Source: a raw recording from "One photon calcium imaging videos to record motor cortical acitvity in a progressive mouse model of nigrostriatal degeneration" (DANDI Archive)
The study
The authors image primary motor cortex (M1) repeatedly in freely moving MitoPark mice, which progressively lose nigrostriatal dopamine neurons, and in controls, during a reach-to-grasp task. They ask how cortical activity and skilled movement relate to declining striatal dopamine.

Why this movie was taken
It is one of many recordings in the collection, not chosen for its content. This is control mouse ncb1796 at the 14-week age point. Virally delivered CaMKII-GCaMP6f labels excitatory neurons, listed as layer 5 intratelencephalic cells, in M1 opposite the dominant paw; it brightens as calcium rises. A prism lens gives a side view. Left: fluorescence, including out-of-focus glow; any vessels look dark. Right: same field, local dF/F minus its 25 px blur, which removes field-wide changes, zeroed at each pixel's 25th percentile; -0.6% black, +7.4% white. Vessel edges can also show there with motion or width changes. The 59.45 s excerpt has 171 frames, each averaging 7 raw frames taken at 20 Hz (about 0.35 s per frame), so fast events are blurred. No motion or bleaching correction was applied for this movie. Reach times and spatial scale are not given; the picture may be rotated or mirrored.

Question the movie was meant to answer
Where and when does local calcium signal change in M1 of a control mouse during a reach-to-grasp session?

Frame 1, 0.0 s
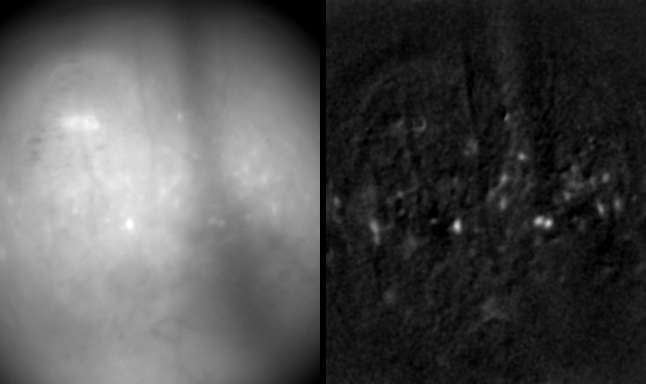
This is the forelimb-controlling motor cortex of a control mouse with its dopamine supply intact, seen from the side through a prism. GCaMP6f reports calcium in excitatory neurons, listed as layer 5 intratelencephalic cells, which in other work link M1 to the dorsal striatum of both sides (PMC10601372), where dopamine modulates their synapses. When such a neuron fires, voltage-gated channels admit calcium; the indicator brightens within tens to hundreds of milliseconds and fades more slowly, as calcium is pumped out or buffered. Each glow therefore reports recent spiking, possibly from before this frame. It probably reports bursts, because even with two-photon imaging of wide fields most single spikes go undetected (PMC8060029). The experiment asks which cells become active, and when, as the mouse reaches and grasps.

At this moment activity is sparse. A few compact, soma-sized sources stand above their own baselines, strongest in one cell left of the dark, probably vascular band and in two touching sources, likely neighbouring neurons, beside its lower part. Weaker sources lie across the same middle zone, while tissue above and below is nearly quiet, perhaps reflecting where labelled somata lie in focus. The elongated bright patch at upper left barely registers as change, so its fluorescence is mostly steady; the thin crescent on its edge is probably movement. Whether the animal is reaching is unknown.

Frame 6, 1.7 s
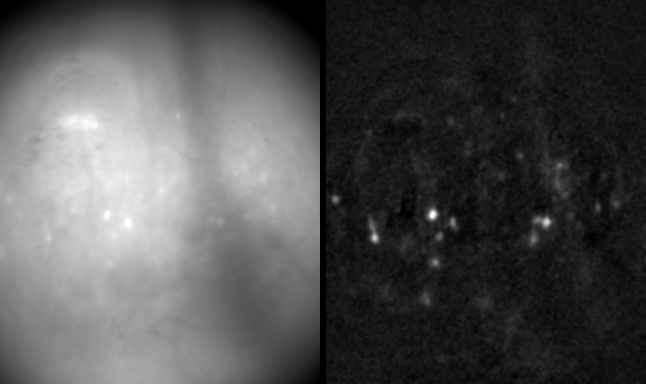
A small group of excitatory neurons left of the vascular band becomes active almost together. Between 0.3 and 0.7 s, several soma-sized sources appear in a loose column beside and below the cell that was strongest at the start. Most peak near 1.0 s and then weaken, but the uppermost keeps brightening to 1.7 s, so it is probably still firing while its neighbours' calcium clears. The starting cell is already fading.

The source at far left brightens at its lower end, with a thin streak rising from it. This is probably a soma with calcium in its apical dendrite, which in layer 5 pyramidal cells points toward the pia; a second overlapping cell is possible. Beside the band, one of the paired neurons strengthens and a third joins below.

Such near-simultaneous onsets suggest shared input, perhaps movement-related. Edge texture across the field fades after 0.7 s, so some weak sources I noted earlier were probably movement.

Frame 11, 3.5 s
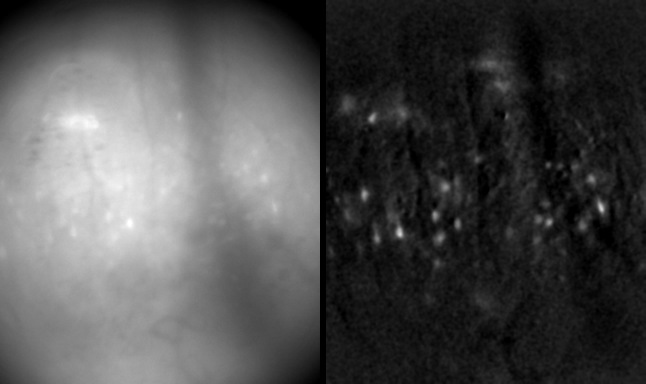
The first active group winds down as a different, larger set of neurons takes over. The brightest cell of the left-hand column fades steadily from 1.7 s to about half by 3.5 s, and the far-left soma halves in a little over a second. GCaMP6f usually falls faster than this after a few spikes, so either firing tapers or calcium clears slowly in these cells; the fading alone cannot say which. The far-left soma and its streak dim together, which fits one cell with its dendrite but does not prove it. The neuron below the column's top cell stays active.

From about 2.8 s, and most clearly between 3.1 and 3.5 s, new soma-sized sources rise on both sides of the vascular band: at far right, within and left of the old column, and near the steady bright patch. The strongest also brighten in the raw fluorescence, so real calcium entry is likely. M1 is probably recruiting a second ensemble, perhaps for another movement phase.

Tissue shifts slightly sideways and vessel edges sharpen at 3.5 s, suggesting the animal moves; weaker sources and the diffuse glow above remain uncertain.

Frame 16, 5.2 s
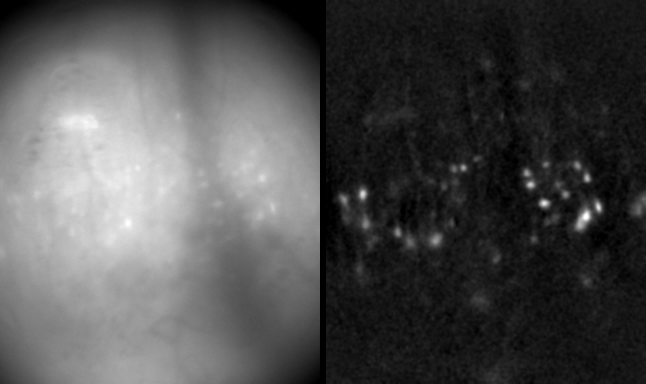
The second ensemble builds into a sustained active state, and its strongest part is now to the right of the vascular band. Beside the band, two neighbouring neurons rise from 3.8 s and, with a third below them, stay bright to 5.2 s. Farther right, an elongated source, perhaps two overlapping somata, brightens by 4.2 s and is still climbing, so it is probably still firing. For cells that merely hold for a second, residual calcium could be enough, since cells of the first group took one to two seconds to halve.

Membership changes meanwhile. The lower pair of cells on the right weakens as others join above it and at the field's right edge, near 4.9 s. Left of the band, one bright soma starts to fade by 4.2 s, a neighbour below the old column peaks around 3.8–4.5 s, and a far-left soma peaks near 4.7 s. A short chain of sources comes and goes, either small cells or parts of a dendrite. Such staggered timing suggests shared drive with cell-specific tuning, but a link to reaching is unproven.

The source I called recruited near the steady bright patch fades as edge texture subsides, so it may have been movement.

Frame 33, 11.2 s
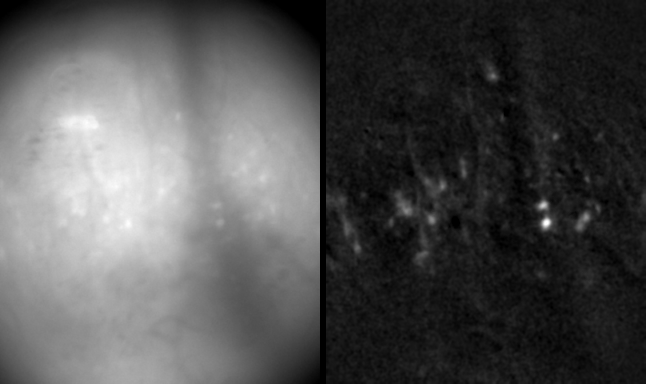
The second ensemble winds down cell by cell, leaving activity concentrated in a few neurons right of the vascular band. The two upper cells beside the band fade between 5.2 and 9.1 s, and the elongated source holds until about 9 s before weakening. The soma below them instead strengthens from 7.0 to 7.7 s, rises again near 9.1 s and stays bright to 10.1 s; these repeated rises, more than its persistence, show that it keeps firing. Its lower neighbour, weaker until then, becomes the brightest cell by 11.2 s as it dims. Both somata stay in place, so this is a real handover, perhaps reflecting different tuning or shifting input.

Left of the band, the lower group fades by 7.3 s and weaker cells come and go. One soma falls below its usual low level from about 8 s onward, and its raw fluorescence is also dimmer, so a previously active cell has probably gone quieter, though a focus shift could contribute. Movement streaks at 8.4 and 11.2 s make many weak sources there uncertain.

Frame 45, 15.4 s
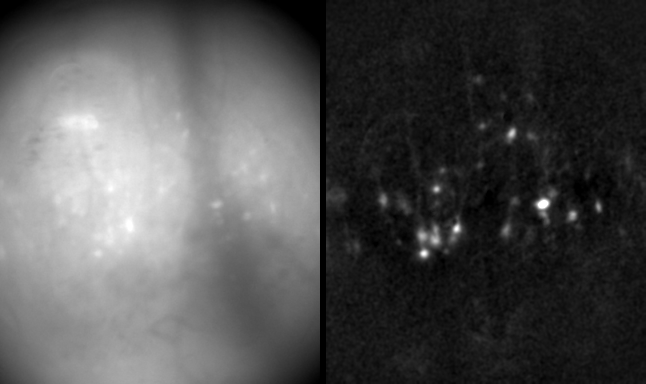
M1 switches to a new active ensemble, partly by bringing back cells that had gone quiet. At the right edge of the vascular band, the earlier handover reverses: the lower soma weakens from 12.6 s while its upper neighbour rises from 13.3 s and becomes the brightest cell by 14.7 s. Neighbouring cells therefore alternate, perhaps because they receive different inputs or inhibit one another through local interneurons.

Left of the band, one source peaks at 11.9 s and fades. A tight group below it then builds from 12.9 s, with more somata joining by 14.7 s; some are still brightening at 15.4 s, so their firing continues. A streak above this group may be calcium in apical dendrites, although vessel edges sharpen with movement at 12.6 s. The soma that had dimmed now borders a bright source, either its own recovery with a slight shift or an adjacent cell.

The elongated source on the right fades as two compact cells replace it. Nearer the top, one source flares at 13.3 s and another by 15.4 s, perhaps shallower neurons or dendrites.

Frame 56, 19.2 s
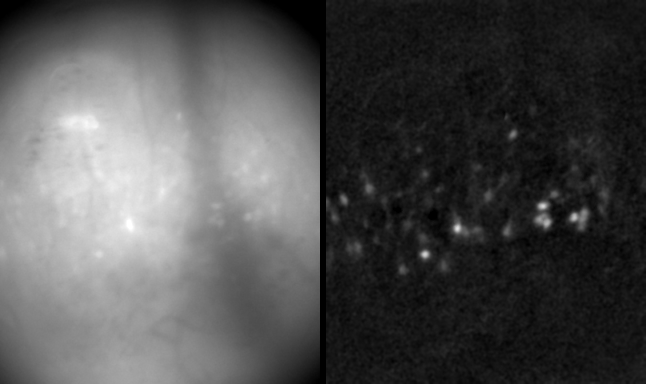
The ensemble thins left of the vascular band while neurons to its right are recruited. At the band's right edge, at least two neurons just below the upper soma rise sharply together from about 17.2 s and peak near 17.9 s. The upper soma still glows, but it has been falling since 14.7 s and has already halved, so much of its signal is probably left-over calcium. The upper cell and the lower pair thus again seem to fire at different times, which fits separate inputs or local inhibition, while the lower two probably share drive. Farther right, one cell brightens by 16.8 s and close neighbours join it by 17.5–17.8 s, so recruitment spans two local clusters.

Left of the band, most of the tight group fades by 17.5 s. Its lowest soma and the cell with an upward streak outlast it, having held near their peaks until about 17.5 s, probably through continued firing. The streak's attachment to that soma supports a calcium-filled apical dendrite. A far-left pair peaks around 16.8–17.8 s, and the bright shallower source declines gradually after 16.1 s.

Movement texture at 18.5 s obscures weak sources, but the main clusters persist afterward, supporting real calcium activity.

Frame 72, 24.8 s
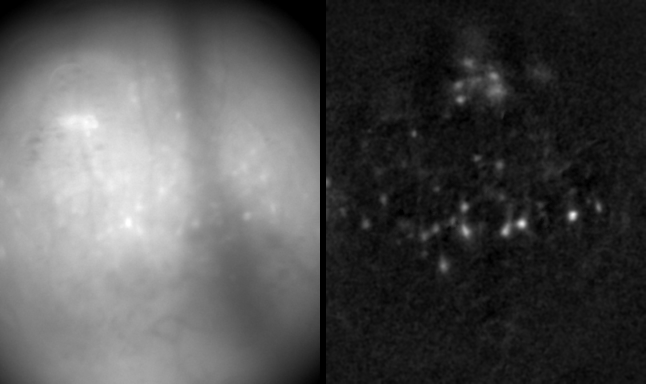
M1 activity spreads into upper tissue that had been mostly quiet. Left of the vascular band, one source with a soft halo appears at 23.1 s, others join by 23.8 s, and at least five glow by 24.8 s. Fine spots also brighten in the raw fluorescence, supporting calcium entry. If up is toward the pia, as the dendrite-like streaks suggest, these may be apical tufts of layer 5 cells or shallower labelled somata. The staggered onsets fit several cells or branches better than one tuft filling at once. My first note's idea that labelled cells may be missing there now looks too simple.

Below, the trio at the band's right edge fades after 21.0 s and is weak by 22.0 s, while one cell farther right stays bright. At the band's left edge, a soma tapering upward, probably into its apical dendrite, strengthens by 20.3 s, dips, then recovers; a neighbour within the band becomes bright by 24.8 s. A left-hand column flares at 20.3 s and fades. Movement streaks at 22.0 s make weak sources uncertain.

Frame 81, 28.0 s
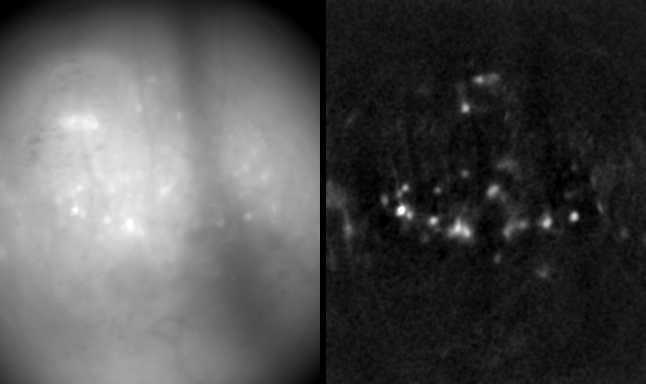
M1 keeps its upper tissue active in a changing set of spots while neighbouring excitatory neurons of the middle zone, never silent, join one after another. In the upper cluster, diffuse glow and several sources fade after 25.2 s. One spot between them peaks at 26.6 s, another joins beside it, and a lower one lights by 28.0 s. These separate time courses favour several cells or independently active branches over a single tuft.

Far left of the vascular band, one soma rises at 25.2 s, peaks near 25.9 s and fades, while the cell just below it builds from 26.6 s to become the brightest by 28.0 s. The staggering suggests shared drive reaching cells with different tuning. Between 27.3 and 28.0 s, a group nearer the band brightens sharply, also in raw fluorescence, so a new burst of firing is likely.

The pair at the band weakens from 25.9 s as a neuron above stays active from 26.6 s. The cell farther right remains bright throughout, probably still firing. Streaks at the far-left edge at 28.0 s are probably movement.

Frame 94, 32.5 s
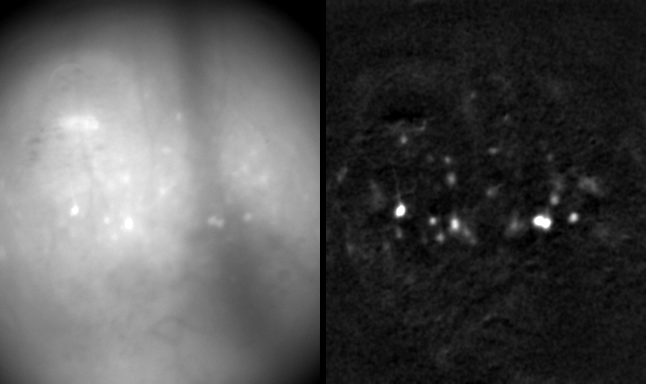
M1's ensemble first subsides, then re-forms around a few strongly active excitatory neurons. From 28.0 to 29.4 s, most middle-zone sources weaken together, consistent with declining shared drive; the upper cluster also fades and is nearly gone by 32.5 s. At the vascular band's right edge, a second soma joins its neighbour by 30.1 s. Both climb for about two seconds to peaks near 32 s, also in raw fluorescence, so probably both are firing repeatedly. The cell farther right, which had been slowly dimming, brightens again at 30.1–30.4 s, so it too is probably driven anew.

The far-left soma outlasts the neighbours above it, and from about 30.4 s a thin process rises from it. This is probably calcium in its apical dendrite, perhaps admitted by back-propagating spikes. The process remains attached after movement texture subsides, strengthening the idea that up is toward the pia. Between these sites, the central group dips and partly recovers around a compact soma, with smaller neighbours clear by 31.8 s. Field-wide streaks at 31.1 s show that tissue movement accompanies this reactivation, though its link to reaching remains unknown.

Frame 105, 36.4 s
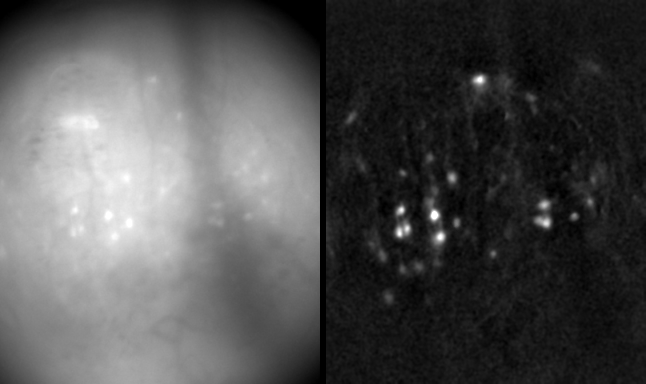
M1's ensemble winds down, then a new one forms in the middle zone and upper tissue almost together. From 32.5 to 34.3 s, the pair at the vascular band roughly halves, a common rate of fading in this tissue, so its firing has probably nearly stopped. The far-left soma loses only about a sixth, so its firing probably tapers instead. That cell's faint apical process fades by 33.9 s, before its soma; in other layer 5 neurons, calcium signals also rise and fall faster in dendrites than in the soma (PMC6974354), though blur also hides weak processes.

From 35.0 s, two neurons just below that soma brighten and become distinct by 36.4 s. Nearer the band, one cell rises from 35.0 s and another surges by 36.4 s, both also in raw fluorescence, while the previously dominant central soma weakens. A third neuron joins the band pair, and faint deeper sources appear.

Upper sources emerge from 35.0 s, one flaring left of the band by 36.4 s. Their rise with the middle zone makes input shared across depths plausible.

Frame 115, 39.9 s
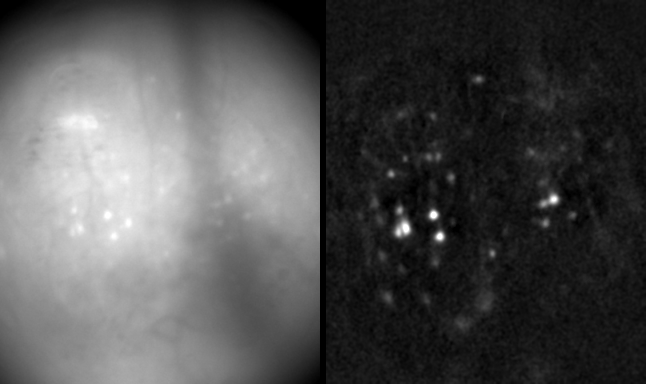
M1 keeps a small core of neurons active while the rest of the ensemble turns over. The two somata nearest each other left of the vascular band stay bright throughout, also in raw fluorescence, with small dips and renewed rises. Cells here usually lose half their signal within one to three seconds, so these two are probably still being driven to fire. A streak above the upper one fades from the start and is nearly gone by 38.2 s, while the soma's signal holds. That could mean faster clearance or less calcium entry in an apical dendrite, or a separate overlapping cell.

The upper-tissue source instead fades steadily from 37.4 s, so its co-activation with the middle zone was brief. At the band's right edge, the trio dims as a neuron just above and beside it appears at 37.1 s and becomes the brightest there by 39.2 s. Farther left, one of the three clustered cells, dimming since its first flare near 36 s, surges again from 39.6 s, its neighbours changing little. Such local differences argue for cell-specific inputs on top of any shared drive.

Diffuse glow emerging deeper from 38.8 s may be out-of-focus cells.

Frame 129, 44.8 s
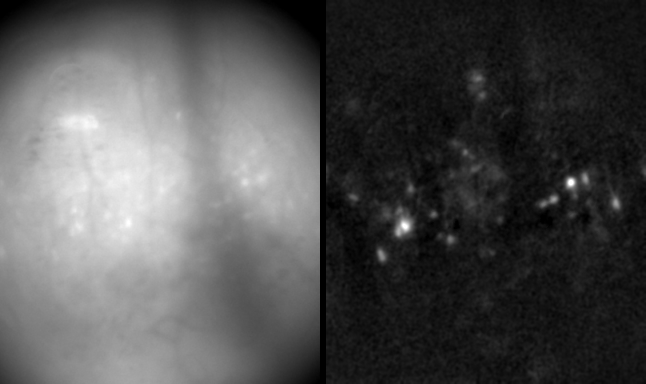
M1 briefly recruits neurons across the middle zone and upper tissue, then narrows to a different set on both sides of the vascular band. By 41.6 s the far-left cluster peaks, a second soma joins its neighbour at the band's right edge, and paired upper sources flare while small cells appear between them. This overlap again favours shared input, although the tissue shifts briefly at 40.2 s, so movement accompanies its start.

Activity then ebbs at cell-specific times. The lower core soma declines from about 40 s and the upper from about 42 s; each then loses half its signal in roughly two seconds, a common rate here, so their sustained firing has probably ended and both are weak by 44.8 s. The band pair weakens from about 42 s as a neuron above and right of it lights sharply by 44.1 s, also in raw fluorescence; others farther right follow by 44.8 s. A deeper far-left soma with an upward process flares near 43.8 s. The far-left cluster dims, then rebounds at 44.8 s, probably through renewed firing.

The deeper glow fades, while a diffuse patch between the clusters emerges, perhaps neuropil or out-of-focus cells.

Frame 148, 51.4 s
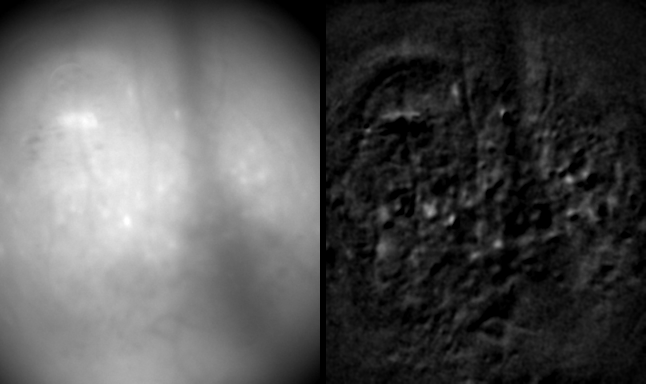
M1's far-left ensemble surges once more, then activity passes to neurons deeper in the middle zone. From 45.1 to 45.8 s, several clustered somata brighten together, also in raw fluorescence; movement streaks exaggerate this peak, but the cells remain active at 46.9 s and decline by 48.3 s, so real firing is likely. The neurons right of the vascular band fade over the same period, and the upper pair is nearly gone by 46.9 s, though a neighbouring upper source brightens briefly at 47.6 s. Raw fluorescence meanwhile rises by about 4% at every depth, from 43.4 s to about 48 s. The local view removes this change, which could be neuropil activity, blood volume or focus.

Left of the band, a previously quiet deeper soma becomes the brightest by 49.3 s; its neighbour overtakes it by 50.4 s. Such staggered recruitment again fits shared drive with cell-specific timing. At the band's right edge, one site stays below baseline from about 45 s, later beside a newly active cell, probably because an often-active neuron there has gone quiet. The diffuse patch fades around a compact source, suggesting it includes slightly out-of-focus cells.

At 51.4 s, abrupt tissue displacement makes paired bright and dark edges everywhere, so the apparent activity change cannot be trusted.

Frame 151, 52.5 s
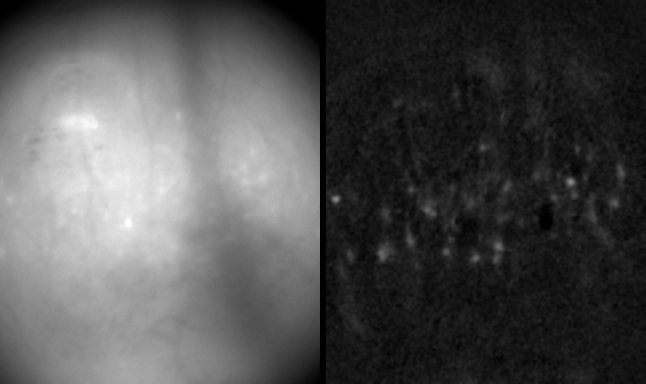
M1 emerges from the abrupt movement with only modest, scattered activity. The tissue springs back by 52.1 s, as expected when the brain shifts briefly against the lens. Calcium from a strong burst during the jolt should still be visible then, yet no large ensemble remains, so the movement probably did not recruit this population strongly. One neuron at the far-left edge is an exception: it rises from 51.8 to 52.1 s and stays clear after the tissue settles.

The two deeper neurons left of the vascular band remain visible through the displacement and its recovery, but they have been dimming since before it, so this is probably left-over calcium. One soma right of the band stays compact and becomes the clearest there, while a lower far-left soma begins to brighten by 52.5 s. Another left-hand source has a thin upward streak at 52.1 s that fades, either dendritic calcium or a residual vessel edge.

The site at the band's right edge remains below baseline after the tissue settles, strengthening the reading that an often-active neuron is quiet. A second low patch left of the band suggests similar quieting among previously active cells.

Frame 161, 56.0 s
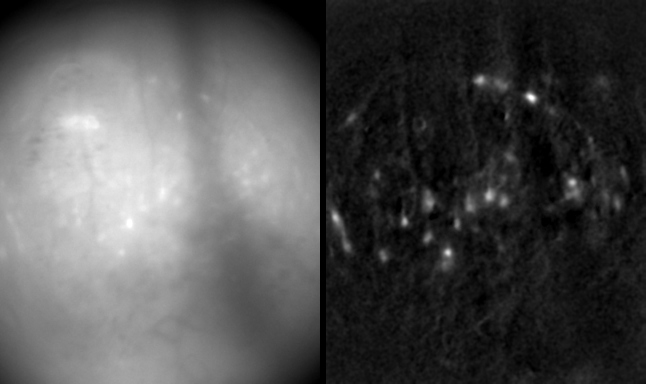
M1 recruits deep neurons first, then a broader ensemble reaching the upper tissue. By 53.2 s, the lower far-left soma and a previously weak deep soma nearer the band brighten together, while the two deep neurons visible through the jolt fade. The deep soma nearer the band sends up a streak, probably calcium in its apical dendrite, that is largely gone by 54.2 s. Its soma loses only about a third of its peak by 56.0 s, slower than most cells here, so it probably fires on at a falling rate while its process again loses signal sooner. Right of the band, one cell peaks around 54 s and then weakens.

A second wave starts near 55.3 s: two upper sources and a slanted far-left process joined to a soma-like lower end appear. By 56.0 s these strengthen and several central neurons surge, also in raw fluorescence. Such overlap fits shared input across depths, but sharpened vessel edges show movement, so fainter elongated sources are uncertain. The site at the band's right edge is harder to see at 56.0 s because the tissue has shifted, but its signal is still below baseline, so that neuron is probably still quiet.

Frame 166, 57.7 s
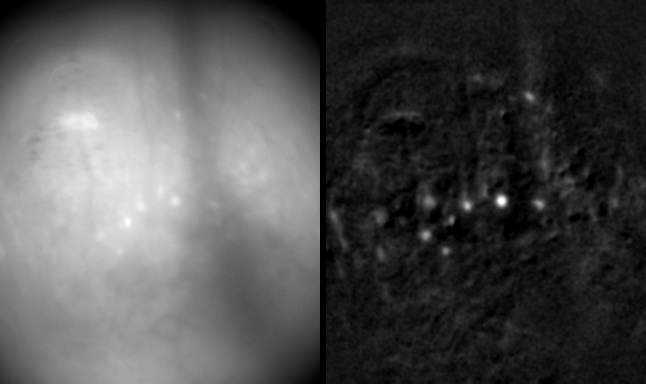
M1's broad ensemble narrows to a few strongly firing neurons in the middle zone. Beside the left edge of the vascular band, one soma rises steeply from 56.3 s, reaches the display limit by 57.0 s and stays there, also standing out in raw fluorescence; its climb lasts about a second, so it probably fired throughout that time. Its formerly brighter neighbour fades over the same second. Adjacent cells again diverge, arguing for cell-specific input. A lower-left soma surges first, at 56.3 s, then declines from about 57.0 s, as expected if its burst was shorter.

At the band's right edge, a cell emerges by 56.7 s and strengthens to 57.4 s, while the cluster farther right fades. The upper sources and the far-left process dim gradually too, so the recruitment across depths was brief; shared drive has probably weakened.

At 57.7 s the tissue shifts, darkening the steady bright patch and adding edge texture, so the final weakening of some cells is uncertain.

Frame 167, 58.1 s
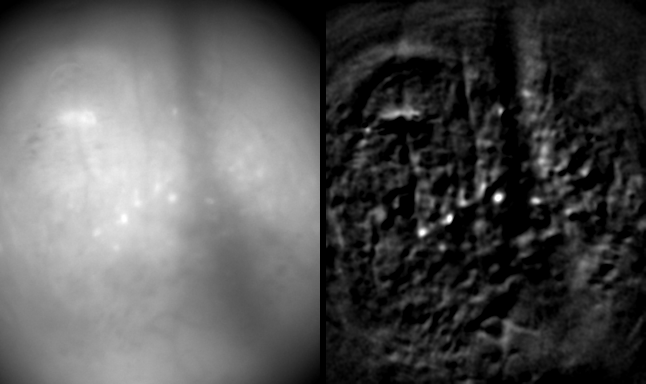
The brain shifts abruptly again, probably because the animal moves, and no new ensemble can be identified in M1 at this moment. Neurons on both sides of the vascular band move together, up and to the left, in raw fluorescence while keeping their arrangement. This fits tissue sliding past the lens rather than cells changing activity independently. The dark trough and bright strip flanking the band, and the paired edges elsewhere, follow from that displacement.

The strong soma at the band's left edge and the cell at its right edge remain compact after moving, so their calcium is probably still raised. The two lower-left somata seem to surge, but their raw fluorescence changes little. Bright cells now probably cover pixels with dimmer baselines, so new firing is not shown. A spot above, beside the band, and the V-shaped central source are similarly suspect. Whether this movement is a reach is unknown; a later settled view is needed to reveal any cortical response.

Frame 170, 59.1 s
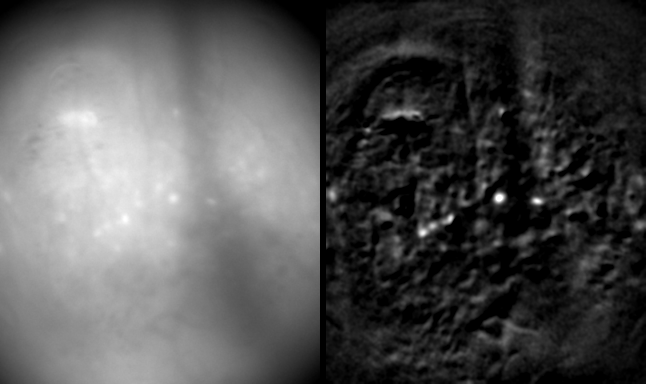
M1 keeps a few neurons strongly active while the brain stays displaced for about a second, unlike the quicker spring-back after the earlier jolt, perhaps because the animal is holding a changed posture. The soma at the left of the vascular band holds its level and the one at the right slowly strengthens; by 59.1 s both stand out even as the edge texture weakens and the tissue drifts slightly back. They also remain clear in raw fluorescence. The left one has barely dimmed since 57.0 s, although cells here usually lose about half their signal in one to three seconds, so both are probably still firing.

At the far-left edge, a source appears by 58.8 s and persists, also in raw fluorescence, so a newly active cell is likely, though tissue sliding into view could contribute. A small source also emerges between the two lower-left somata as the upper of these weakens, possibly a neighbouring cell. The V-shaped central source fades with the edges, supporting its reading as movement. No broad ensemble accompanies this shift.

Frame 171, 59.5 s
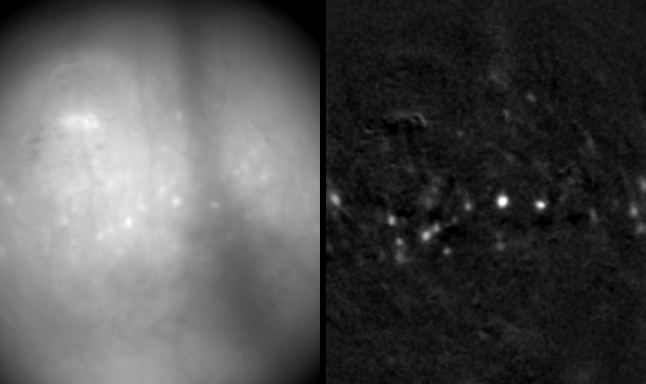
M1 settles back into place with a sparse set of active neurons, giving the undisturbed view needed to judge the last movement. As the tissue returns and edge texture collapses, the two somata flanking the vascular band move with it and stay bright in both views. The left one has now kept almost the same brightness for about 2.5 s, long enough for many cells here to lose half their signal, and the right one is still rising, so continued firing is likely in both.

The far-left-edge source also survives, favouring a newly active cell over tissue sliding into view. Of the two lower-left somata, the lower one and the small neighbour beside it remain, so their calcium is probably raised. The upper falls near its baseline while still bright in raw fluorescence, so its apparent surge was largely displacement.

Several weaker somata on the far left and at the right edge are now distinct, but they may have been hidden rather than just recruited. Upper tissue is nearly quiet, so no broad ensemble follows this movement, at least so far.

